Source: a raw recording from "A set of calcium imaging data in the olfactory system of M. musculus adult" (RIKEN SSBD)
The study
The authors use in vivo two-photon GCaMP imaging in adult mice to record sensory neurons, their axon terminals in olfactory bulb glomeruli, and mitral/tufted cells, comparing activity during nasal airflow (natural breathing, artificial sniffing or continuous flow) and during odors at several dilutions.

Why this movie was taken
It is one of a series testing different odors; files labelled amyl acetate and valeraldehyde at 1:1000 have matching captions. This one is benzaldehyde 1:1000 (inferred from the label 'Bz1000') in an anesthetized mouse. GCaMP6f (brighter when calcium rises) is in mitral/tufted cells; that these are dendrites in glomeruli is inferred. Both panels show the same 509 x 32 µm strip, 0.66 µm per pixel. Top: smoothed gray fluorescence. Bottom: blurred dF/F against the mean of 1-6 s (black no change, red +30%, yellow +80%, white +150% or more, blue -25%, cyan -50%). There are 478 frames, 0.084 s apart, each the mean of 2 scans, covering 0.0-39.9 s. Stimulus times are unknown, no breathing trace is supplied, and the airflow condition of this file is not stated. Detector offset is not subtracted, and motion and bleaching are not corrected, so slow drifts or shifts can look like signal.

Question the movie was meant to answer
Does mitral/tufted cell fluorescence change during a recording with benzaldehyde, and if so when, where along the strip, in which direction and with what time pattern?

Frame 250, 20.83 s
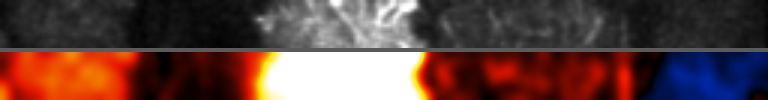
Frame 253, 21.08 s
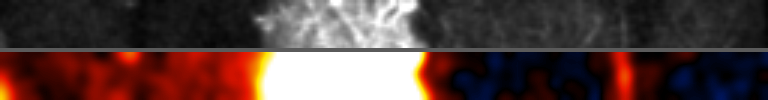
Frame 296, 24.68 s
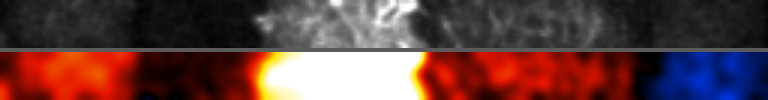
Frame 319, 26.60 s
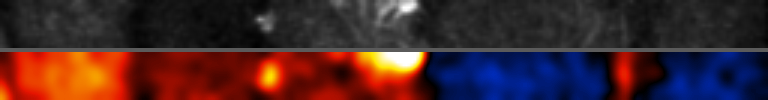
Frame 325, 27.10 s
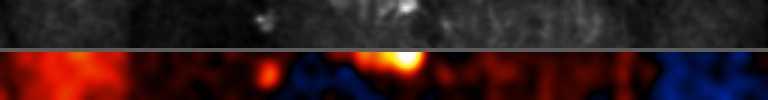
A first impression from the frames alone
Delayed excitation builds up in a non-adjacent glomerulus and peaks after the main odor response has collapsed. Seen: the far tufts rise weakly by 18-19 s, jump to about 41% at 20.83 s and stay at 12-34% through the odor. They reach about 50% at 27.5-28.8 s, after the middle tufts are back near their mean, and fade only by about 38 s. No burst before 16 s exceeded 22%. The rise fills the territory and stops at the dark border. Known: glutamate input to mitral/tufted tufts can build slowly or outlast odor (PMC8059884). Inference: slowly facilitating input, slow odor clearance at one receptor, or release from inhibition when the middle glomerulus stops. The build-up starts during the odor, so release cannot be the whole cause. The notes record no such rise in two other odor recordings of the same field.

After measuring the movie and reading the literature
One glomerulus answers late and outlasts the odor
In a single recording from one anesthetized mouse, one smell-processing unit brightened slowly during a presumed ten-second puff of benzaldehyde, was brightest just after a more strongly driven unit about 0.1 mm away had switched off, and faded over about ten more seconds; it gave no comparable response to two other odors.

Tests this finding needs and does not have come first. There is no repeat benzaldehyde trial, clean-air trial, varied odor duration, breathing trace, input recording or z-motion control. Everything below is 1 trial in 1 mouse, and a fit test for a separate odor-offset component came out against it.

Glomeruli are receptor-specific units of the olfactory bulb, and mitral and tufted tufts inside them carry their output. Here the middle glomerulus brightens at 16.2 s, stays beyond the display limit and falls to half-level at 26.4 s. Two other odor recordings of the same field switch at nearly the same times, so an odor period of about 10 s is inferred.

The far territory behaves differently, as the first reader saw. It is +6% at 18-20 s, +13% at 20-22 s, +23% at 22-26 s and +39% at 26.4-29 s, against 2% noise per second-long mean. It peaks at 27.7 s, loses half of that in 5.1 s and is nearly gone at 40 s. It rises as a whole and stops at its border. Of five territories measured, only this one peaks after the middle has collapsed; the dim one rises slightly and stays up. In 2 of 2 recordings with other odors it shows no comparable response, though amyl acetate has a very small deflection at the same time.

Could the excerpting have made it? The two-scan average, blur, color scale and F0 of 1-6 s cannot create a ten-second selective rise in one territory; the gray panel, which uses no F0, shows the same peak. Uncorrected z-motion is the remaining technical doubt. Undeducted offset changes absolute size only.

The 20.83 s 'jump' is a brief burst. I first read the peak as a slow rise plus a distinct offset bump. The timing suggests this, but one smooth curve fits about as well (p = 0.27), so it stays a possibility. I also withdraw two side claims, lack of breathing coupling and doubled burst rate, because controls showed low sensitivity or threshold dependence.

So the observation holds, and of the reader's explanations slowly building, slowly ending drive is sufficient. Release from inhibition cannot be the whole cause, as the reader said, and is untested as a partial one.

The nearest paper opened, PMC4219419, already reports slow rise and decay, delayed maxima and occasional OFF responses in mitral cells of anesthetized mice given 15-s odors; PMC8059884 reports slow and outlasting glutamate drive onto tufts. What remains is one more example, at whole-glomerulus level. The probable source paper could not be read.

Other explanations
1. Separate offset excitation, by rebound or release from inhibition when the middle glomerulus stops (about 35% as a contributor, about 3% as the whole cause, because L is already +0.23 before offset). For: timing. Against: smooth curve suffices (p = 0.27). The -0.055 in the first 10 frames is within noise and is not evidence of inhibition.
2. Motion or focus change (about 4%). Against: best shift 0 in L in 9 of 10 blocks (one of 1 display pixel, 0.22 um), pattern correlation 0.94-0.97 after onset, neighbors do not share the course. For: the center-right field shifted 1 display pixel during 20-28 s, structure in L at 27-29 s correlates only 0.89 with baseline, and z-shift cannot be tested.
3. Scattered light from the middle (about 2%). Against: wrong timing; L is not raised in the first second of the middle's response. The +0.03-0.06 before 19 s may be partly spill.
4. Airflow or sniff change at valve switching (about 2%). Against: no comparable response with the other two odors. For: the very small same-time deflection with amyl acetate. No breathing trace.
5. Spontaneous fluctuation (about 2%). Against: nothing similar in three 16-s baselines. One trial cannot exclude it.

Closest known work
Nearest: PMC4219419 (opened). Anesthetized mice, 15-s odors, two-photon imaging of single cells. Same: slow rise and slow decay, persistent increase during the odor, most mitral maxima delayed beyond 3 s, occasional mitral OFF responses; no OFF in almost 1000 external tufted cell-odor pairs. Differs: cell bodies, not a glomerular tuft. Left as new: only that a whole glomerulus's tufts can peak after another, strongly driven one has stopped.
PMC8059884 (opened): slow facilitating rises and prolonged increases after offset in glutamate onto mitral/tufted tufts, with matching calcium patterns. Differs: 2-4 s odors. This narrows the novelty further.
PMC3578271 (opened): OFF responses in juxtaglomerular neurons, shown with varied odor duration, the test missing here.
PMC6397952 (opened): spikes to concentration decrements.
PMC3610170 (opened): mitral/tufted glomerular imaging; apparent offset responses from sniff bursts in awake mice.
PMC4585128 (opened): 30-s odor and habituation.
PMC7073388, PMC6768483, PMC5719977, PMC13646270 (opened for keywords): no matching case in passages read.

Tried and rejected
Claims of my own withdrawn after testing:
- Separate offset bump as shown: adding a 2.75-s step to a smooth curve improves the fit by 0.048, inside the surrogate range (median 0.031, 90th percentile 0.065; p = 0.27, 40 surrogates). The peak-minus-flanks statistic (0.158; elsewhere at most 0.063) shows a real peak, but any peaked curve gives a positive value and its window was chosen after seeing the trace.
- No breathing coupling in L: an injected 2.88 Hz modulation of 0.03 gives only 1.6-2.9x during the odor, so weak coupling would be missed. L's fitted amplitude is 0.007, 0.013 and 0.026 before, during and after, similar to some neighbors.
- Bursts doubling in rate: threshold-dependent (8 in 14 s versus 10 in 9 s at 0.06, but 5 versus 3 at 0.10).
Also rejected: the 20.83 s jump as a step; scatter; lateral drift; saturation in L (no saturated gray pixels in columns 0-130). The first registration script failed and was replaced.

